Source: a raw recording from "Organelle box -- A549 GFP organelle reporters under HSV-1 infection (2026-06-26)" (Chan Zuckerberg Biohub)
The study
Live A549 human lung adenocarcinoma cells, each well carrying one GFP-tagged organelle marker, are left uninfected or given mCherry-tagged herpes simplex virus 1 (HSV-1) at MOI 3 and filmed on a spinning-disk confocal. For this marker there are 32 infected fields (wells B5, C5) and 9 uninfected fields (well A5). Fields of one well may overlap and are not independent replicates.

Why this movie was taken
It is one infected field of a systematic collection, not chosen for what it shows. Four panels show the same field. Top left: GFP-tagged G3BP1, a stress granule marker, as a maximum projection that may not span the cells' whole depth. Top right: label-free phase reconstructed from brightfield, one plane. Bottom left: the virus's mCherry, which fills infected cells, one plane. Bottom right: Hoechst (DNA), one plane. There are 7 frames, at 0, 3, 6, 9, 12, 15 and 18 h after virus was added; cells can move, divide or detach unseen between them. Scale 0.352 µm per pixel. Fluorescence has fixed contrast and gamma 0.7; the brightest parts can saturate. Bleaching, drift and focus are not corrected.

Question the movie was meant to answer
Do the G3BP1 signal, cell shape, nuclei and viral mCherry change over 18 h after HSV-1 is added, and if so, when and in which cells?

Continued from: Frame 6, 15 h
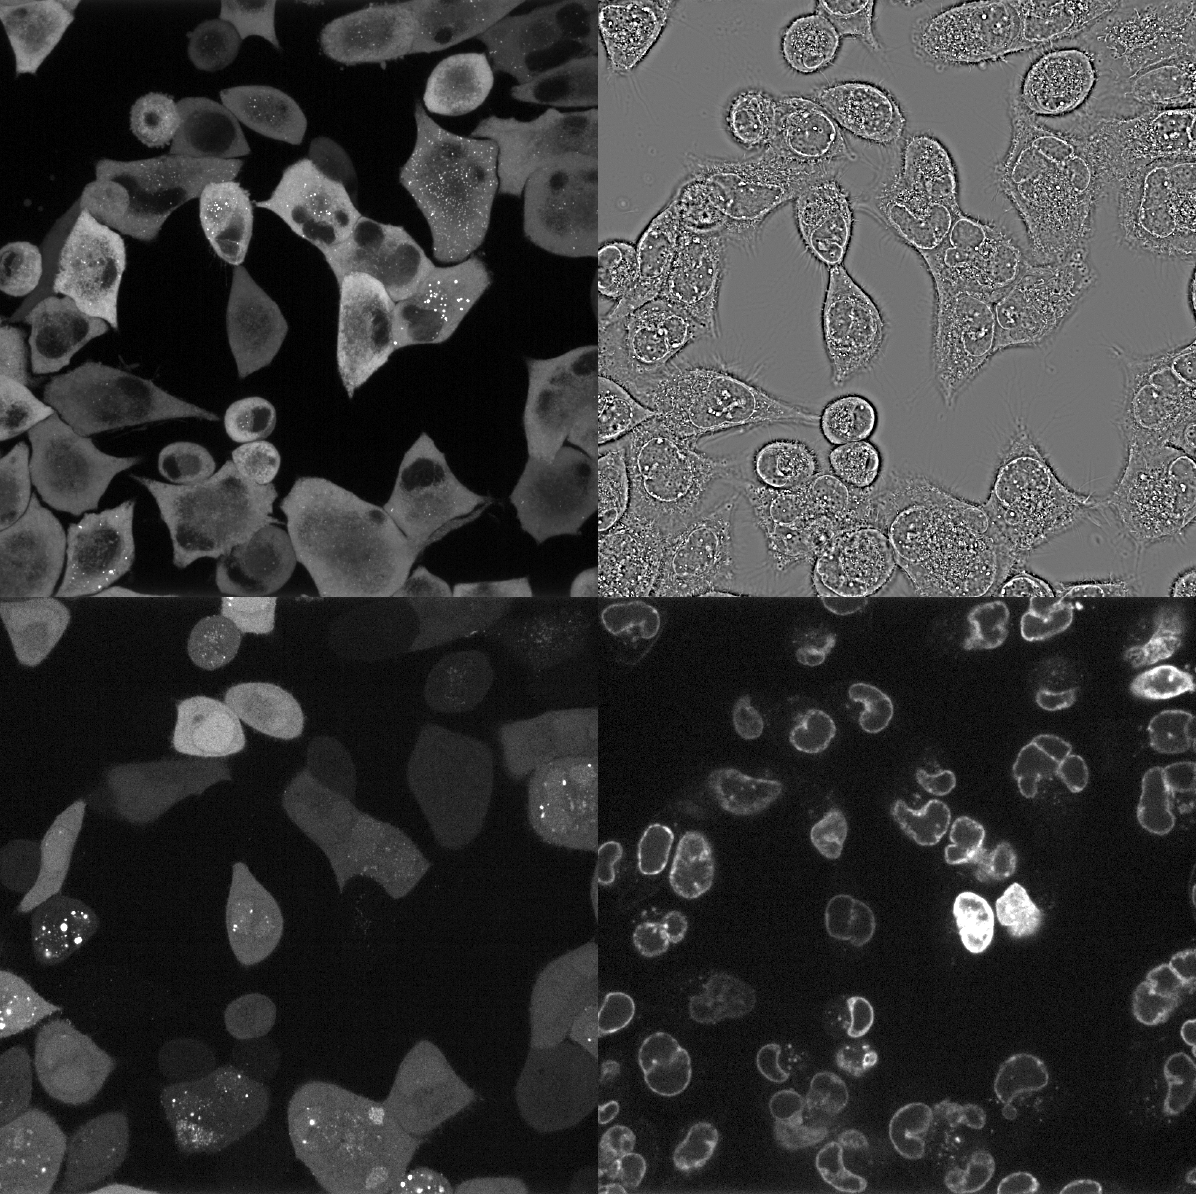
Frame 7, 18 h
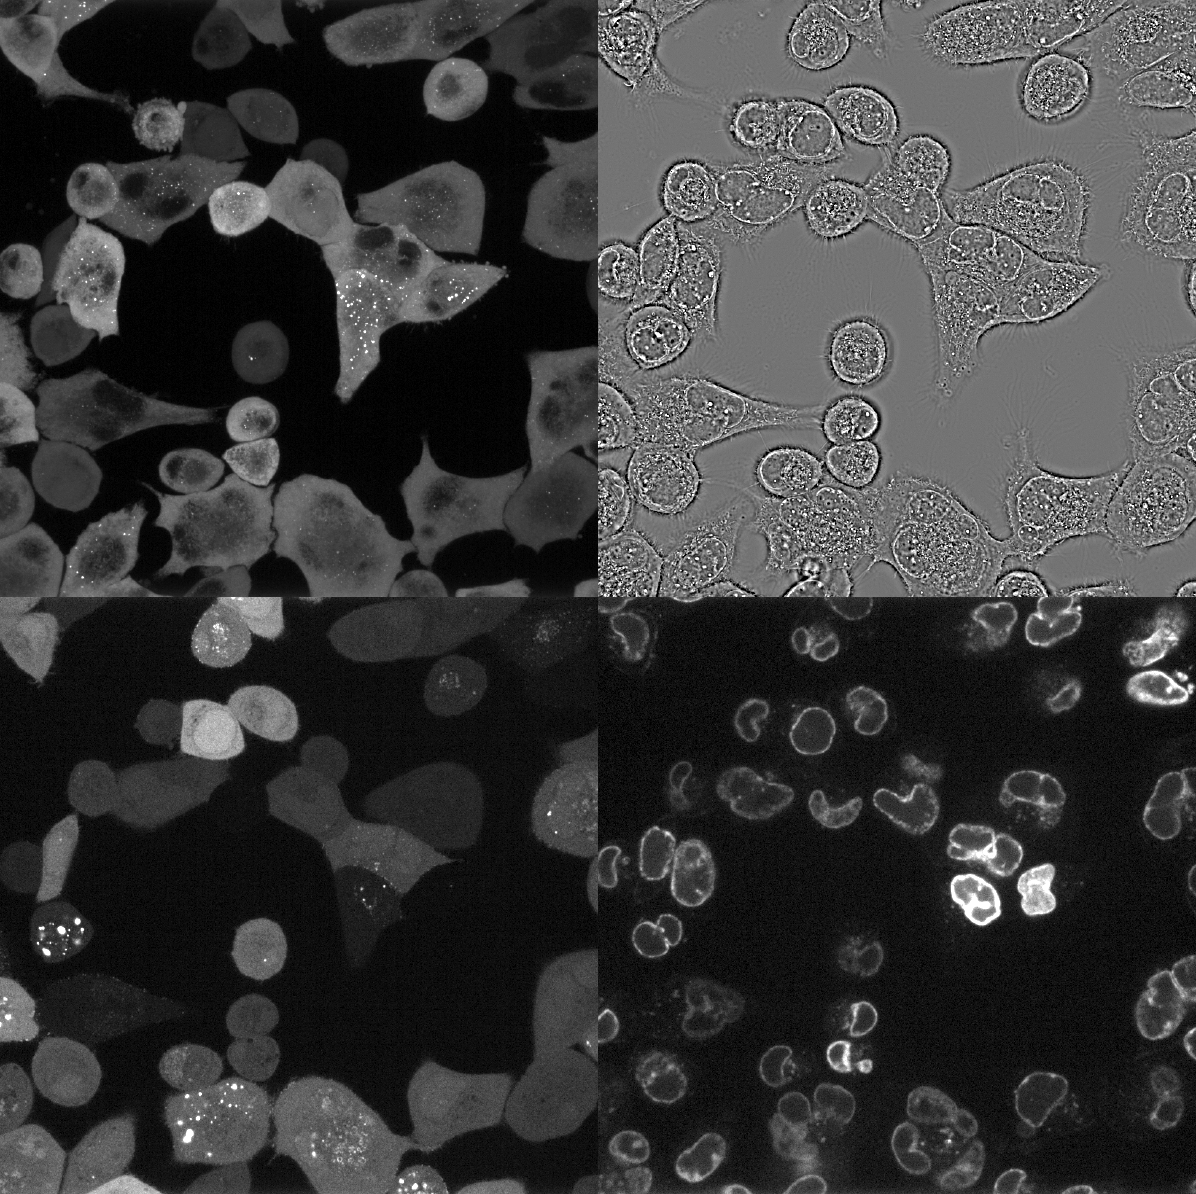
Infected cells are turning G3BP1 condensation both on and off, so in many cells the granules look like a passing phase of a response rather than a fixed state. The brighter partner in the central pair, nearly smooth until now, fills with large puncta as weak mCherry spreads through its cytoplasm. The mCherry specks first seen at 15 h have become bright foci over its nucleus, where the DNA now forms a strong rim around largely dark interiors. Its mCherry-positive neighbour above has only a few finer puncta.

Meanwhile the angular upper-right cell loses most of its puncta while staying mCherry-positive, and the bright positive cell above the pair becomes nearly smooth. The bean-nucleus cell rounds up and loses most of its granules as the first trace of mCherry appears, while its partner rounds too. Viral control of PKR could dissolve granules, but RNA decay or fluctuating stress could too.

Two cells still pair granules with no detectable mCherry: the original granule-bearing cell, whose nucleus has no dark interior, and a bright G3BP1 cell beside the spindle cell, whose puncta have become more prominent. The relation between granules and reporter is therefore a matter of timing and cell.

mCherry reaches nearly every cell, and its foci do not match G3BP1. Most cells remain attached, with no widespread lysis.

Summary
G3BP1 reports how A549 cells handle stalled translation: it stays dispersed until free mRNA or RNA decay drives it into puncta. HSV-1 replicates in the nucleus and, in other work, opposes this response [PMC6821131]. At 0 h the sheet is nearly confluent and G3BP1 smooth. By 3 h a few cells make puncta and the sheet loosens, before any detectable mCherry. mCherry is clear in one cell and barely detectable in about five more at 6 h, then present in about sixteen at 9 h, thirty at 12 h and nearly all by 18 h. Nuclei acquire Hoechst rims around dark interiors, consistent with replication compartments displacing chromatin. Cells round and retract, but some spread again, and most remain attached at 18 h. Puncta first favour mCherry-negative cells, then appear in some positive ones at 15–18 h and fade in others. One cell keeps them from 3 to 18 h without detectable mCherry. PKR signalling opposed by viral proteins could explain this variability, but the movie measures neither.

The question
Largely answered for timing, not for cause. mCherry rises from 6 h. Chromatin margination appears in a few nuclei at 6 h, several at 9 h and most by 15 h; uninfected fields show almost none. Cell cover falls from about 88% to 55%, mostly between 3 and 9 h and partly before detectable mCherry. Two other infected fields, one from each infected well, behave alike, while three uninfected fields keep spreading, with no mCherry. Retraction therefore goes with the inoculated wells, though the controls come from one well, began sparser, and may not have had the same handling. G3BP1 forms puncta in a minority of cells from 3 h, with no simple relation to mCherry; uninfected fields show only sparse specks where examined. Diffuse G3BP1 dims by about 40% in infected fields against roughly 5–15% in uninfected ones, so bleaching alone is unlikely; viral host shutoff [PMC7925104] is a plausible cause. Three-hour gaps hide granule lifetimes.

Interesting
1. Chromatin margination can precede detectable mCherry. The central lobed-nucleus cell is rimmed at 9 h and positive at 12 h. In the pair's brighter partner, nuclear clearing and faint mCherry specks appear together at 15 h, before mCherry fills its cytoplasm at 18 h. The nucleus may reveal infection as early as the reporter or earlier. Moderately confident; test with ICP8 or ICP4 staining and faster imaging.

2. The central pair, with unusually bright Hoechst and possibly sisters, diverges. One keeps puncta, which go from about 50 small to 15–25 larger ones, with no mCherry or dark nuclear interior through 18 h; the other is infected late. Lasting granules could accompany restricted infection, or the cell may have escaped it. Low confidence; test by detecting viral genomes and phospho-eIF2α, and with PKR or RNase L knockouts.

3. Bright mCherry foci, seen from 9 h, do not match G3BP1. In three cells examined most lie inside the nucleus; others are cytoplasmic, beside it. Nuclear foci suggest aggregates or assembly sites more than lysosomes; some fluorescent fusions to the capsid protein VP26 aggregate in nuclei [PMC3432071], but this virus's mCherry fusion is not stated. Confident they are not G3BP1 granules, unsure of their identity; test with capsid and LAMP1 staining, and an untagged virus.

